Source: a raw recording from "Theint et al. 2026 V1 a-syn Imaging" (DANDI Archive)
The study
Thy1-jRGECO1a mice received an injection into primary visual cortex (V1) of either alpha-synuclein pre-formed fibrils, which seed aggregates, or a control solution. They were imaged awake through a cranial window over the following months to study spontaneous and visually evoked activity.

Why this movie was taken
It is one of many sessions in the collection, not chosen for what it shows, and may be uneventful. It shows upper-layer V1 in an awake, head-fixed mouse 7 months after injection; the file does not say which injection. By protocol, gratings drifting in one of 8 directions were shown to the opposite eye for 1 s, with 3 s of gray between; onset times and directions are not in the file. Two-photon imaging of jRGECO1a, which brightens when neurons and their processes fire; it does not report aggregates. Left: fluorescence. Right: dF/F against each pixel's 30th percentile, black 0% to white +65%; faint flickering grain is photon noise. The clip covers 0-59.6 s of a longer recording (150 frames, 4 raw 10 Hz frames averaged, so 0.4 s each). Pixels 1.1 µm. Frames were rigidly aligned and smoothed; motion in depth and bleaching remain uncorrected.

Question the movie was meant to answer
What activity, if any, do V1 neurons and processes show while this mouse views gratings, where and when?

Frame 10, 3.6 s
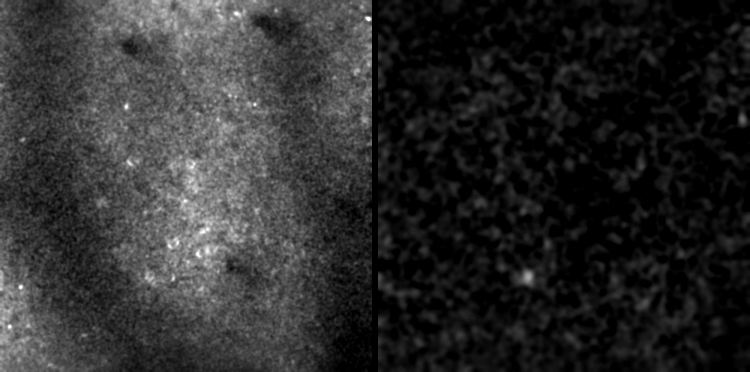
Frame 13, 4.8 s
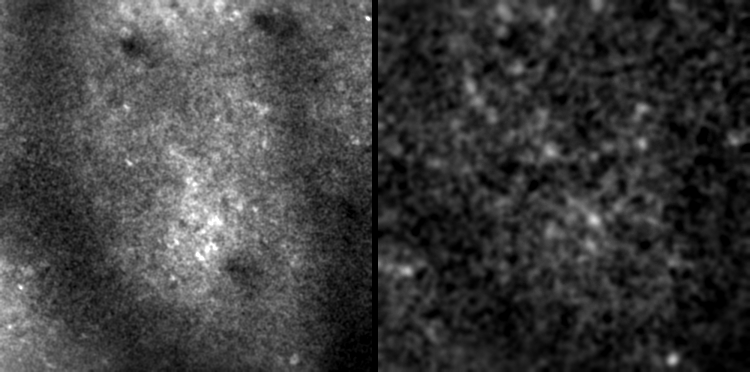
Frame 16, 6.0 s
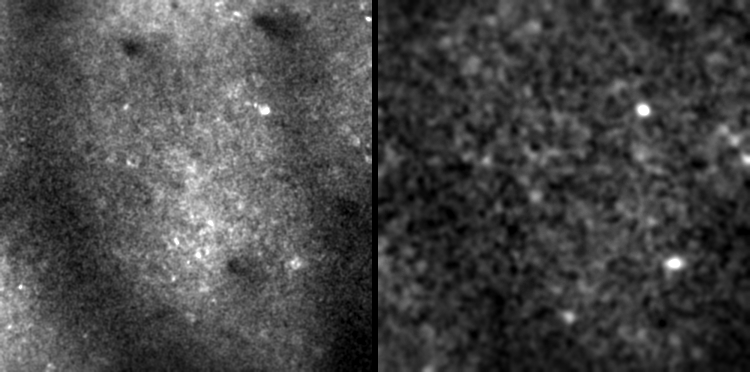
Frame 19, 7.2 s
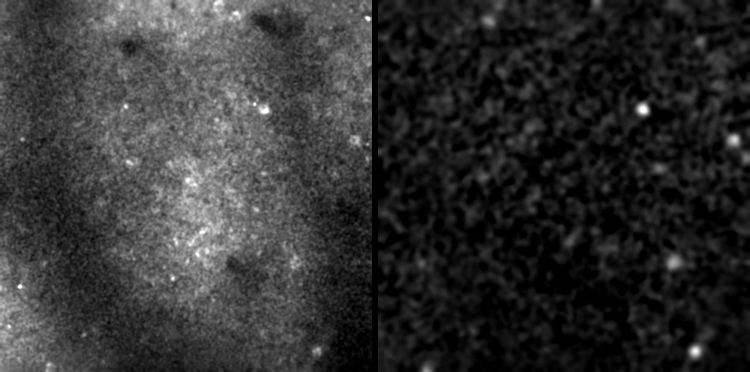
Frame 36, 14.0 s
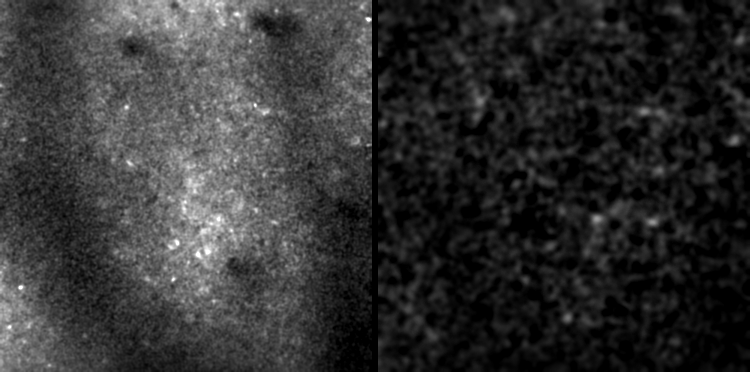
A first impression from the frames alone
One neuron fires mainly as shared activity wanes or is absent. Seen: a ring-like, roughly soma-sized site brightens at 3.6, 14.4, 19.6-20.0, 39.6-40.0, 51.6-52.0 and 56.0 s, mostly when neuropil is falling or nearly dark. At 56.0 s it is almost the only active site in the field. The last two bouts are about 4 s apart. Known: V1 contains offset-responsive cells and cells suppressed by particular stimuli, and the protocol has 3 s of gray between gratings. Inference: it may respond to grating offset, be suppressed during gratings, or rebound from shared inhibition. A simple depth dip is less likely because neighbouring puncta keep their sharpness.

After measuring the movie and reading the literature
One V1 neuron untied from its neighbours' rhythm
While a mouse was shown moving stripes, one real nerve cell lit up seven or eight times in a minute without clearly following the shared rhythm around it, but that is too few events to show that it prefers the quiet moments.

Two tests that the claim needs cannot be run: alignment to the stimulus, whose onsets are not in the file, and the rest of the recording. The tests that could be run do not support firing 'mainly as shared activity wanes'. Five of eight onsets fall when neuropil is below its slow trend, four of five early in the clip but one of three later. Neuropil is falling in six of twelve active frames, as often as overall.

The cell is real. A nucleus-sparing ring appears at one fixed place and brightens by 37-67% at the six times listed, while static puncta and sharpness hold steady. At 56.0 s it is nearly alone. The reader missed a clear event at 12.8 s, and the first frame given, at 3.2 s, shows a neighbouring spot. Seven of eight events appear without neuropil subtraction; the one at 0.4 s does not.

What remains is weak coupling. Its correlation with neuropil is -0.13, matched or exceeded by 17% of time-shifted copies, and is +0.17 before subtraction, so the negative sign is partly a processing effect. It is the lowest of 44 sites on neuropil at active frames, yet its difference from other sites reaches only p 0.087 after correction over 20 sites. Sites active below the neuropil trend occur in all five other movies, no more extreme than shifted data give.

One result goes against this reading. The field carries a 4.0-4.05 s rhythm, seen also in one of two other grating movies and in none of three black-screen ones. Four of eight target onsets, in 4 of 15 cycles, fall in its last quarter, where 8-10% of other onsets fall: corrected p 0.024 at period 4.0 s and 0.055 at 4.05 s. So it probably does not share the population's timing. Whether it prefers a phase of its own is open: p 0.11 against uniform timing, and 0.046-0.40 across thresholds and periods. Frames of 0.4 s are exactly a tenth of a 4.0 s cycle and may flatter the agreement. Offset response, rebound, suppression by gratings and behaviour are all untested causes.

Best account: one weakly coupled V1 neuron, about 60% likely; a late-gray or suppressed cell, about 20%. Soloists are in print (PMC7224697), as is delayed V1 reactivation after brief gratings (PMC4537103). The preprint could not be opened. This concerns one cell in one minute and says nothing about alpha-synuclein.

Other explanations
1) Late-gray, rebound or suppressed-by-grating cell (0.2). For: 4 of 8 onsets in the last quarter-cycle, corrected p 0.024-0.055. Against: only 4 of 15 cycles; p 0.11 against uniform phase; phase test p 0.046-0.40; no stimulus log.
2) Direction-selective OFF response at grating offset (0.08). For: skipped cycles could be non-preferred directions. Against: other onsets concentrate at 0.5-3.0 s of the 4.0 s cycle, so the favoured phase looks well after offset (inference).
3) Behaviour-linked activity (eye movement, whisking, arousal) (0.09): no behavioural record; untested.
4) Depth motion or processing artefact as cause of the brightenings (0.03). Against: steady puncta and sharpness; 7 of 8 events survive without subtraction. For: weak 0.26 correlation with 5 nearby puncta.
5) Alpha-synuclein effect: untestable, injection identity and aggregates are not in the file.

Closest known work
Nearest: PMC7224697 (opened in passages) discusses weakly coupled 'soloists' and strongly coupled 'choristers', crediting Okun et al. 2015 (not opened). Same: diversity of V1 population coupling. Differs: modelling plus Allen data; coupling to neurons rather than neuropil. Left as new under the best account: nothing beyond one more example.
PMC4537103 (Funayama 2015, opened in passages): in awake mouse V1 a grating flash causes long-delayed reactivation starting hundreds of ms later and lasting about 2 s. Same: V1 firing in gray after a grating. Differs: brief flashes, known timing, many cells. Left as new only if rival 1 holds: a late-gray cell after 1 s drifting gratings.
PMC5519560 (opened in passages): grating-driven V1 neuropil is stronger and more reliable than neighbouring somata. Does not, in the passages read, single out off-phase cells.
PMC8643497 (opened in passages): increased spontaneous activity and synchrony in somatosensory cortex after striatal fibrils; no visual stimulus, no bearing on one cell of unknown group.

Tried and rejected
Focus or lateral-motion artefact: rejected. Anti-correlation with neuropil: not significant. Anti-coupling beyond what the extreme of many cells gives under joint shift: no (p 1.0). Locking to the 4.0-4.05 s cycle: fragile (p 0.03-0.40 over period, threshold and null), although the same movie yields a clear population rhythm. Being an outlier among sites in neuropil at onset: p 0.0003 alone, 0.087 corrected; that resampling treats onsets as independent although cells fire together, so its p values are probably too small. Surplus of antiphase cells: 2 of 20 in the main movie, 8 of 26 in mouse 328, 0 of 12 in mouse 123, against 25% by chance.
Processing: near-ring subtraction moves the target-neuropil correlation from +0.17 (raw) to -0.14 and creates the 0.4 s event, so any negative sign is partly made by subtraction; events at 3.6-56 s do not depend on it. Averaging 4 raw frames limits timing to 0.4 s, exactly a tenth of a 4.0 s cycle, which can sharpen apparent phase agreement. One optical plane cannot exclude depth change. The excerpt holds about 15 of the cycles in a 150 s recording. The dF/F panel's fixed black level hides weak neuropil and makes the field look darker than it is. A check ended in a script error after its main results; the missing histogram was redone in a check.

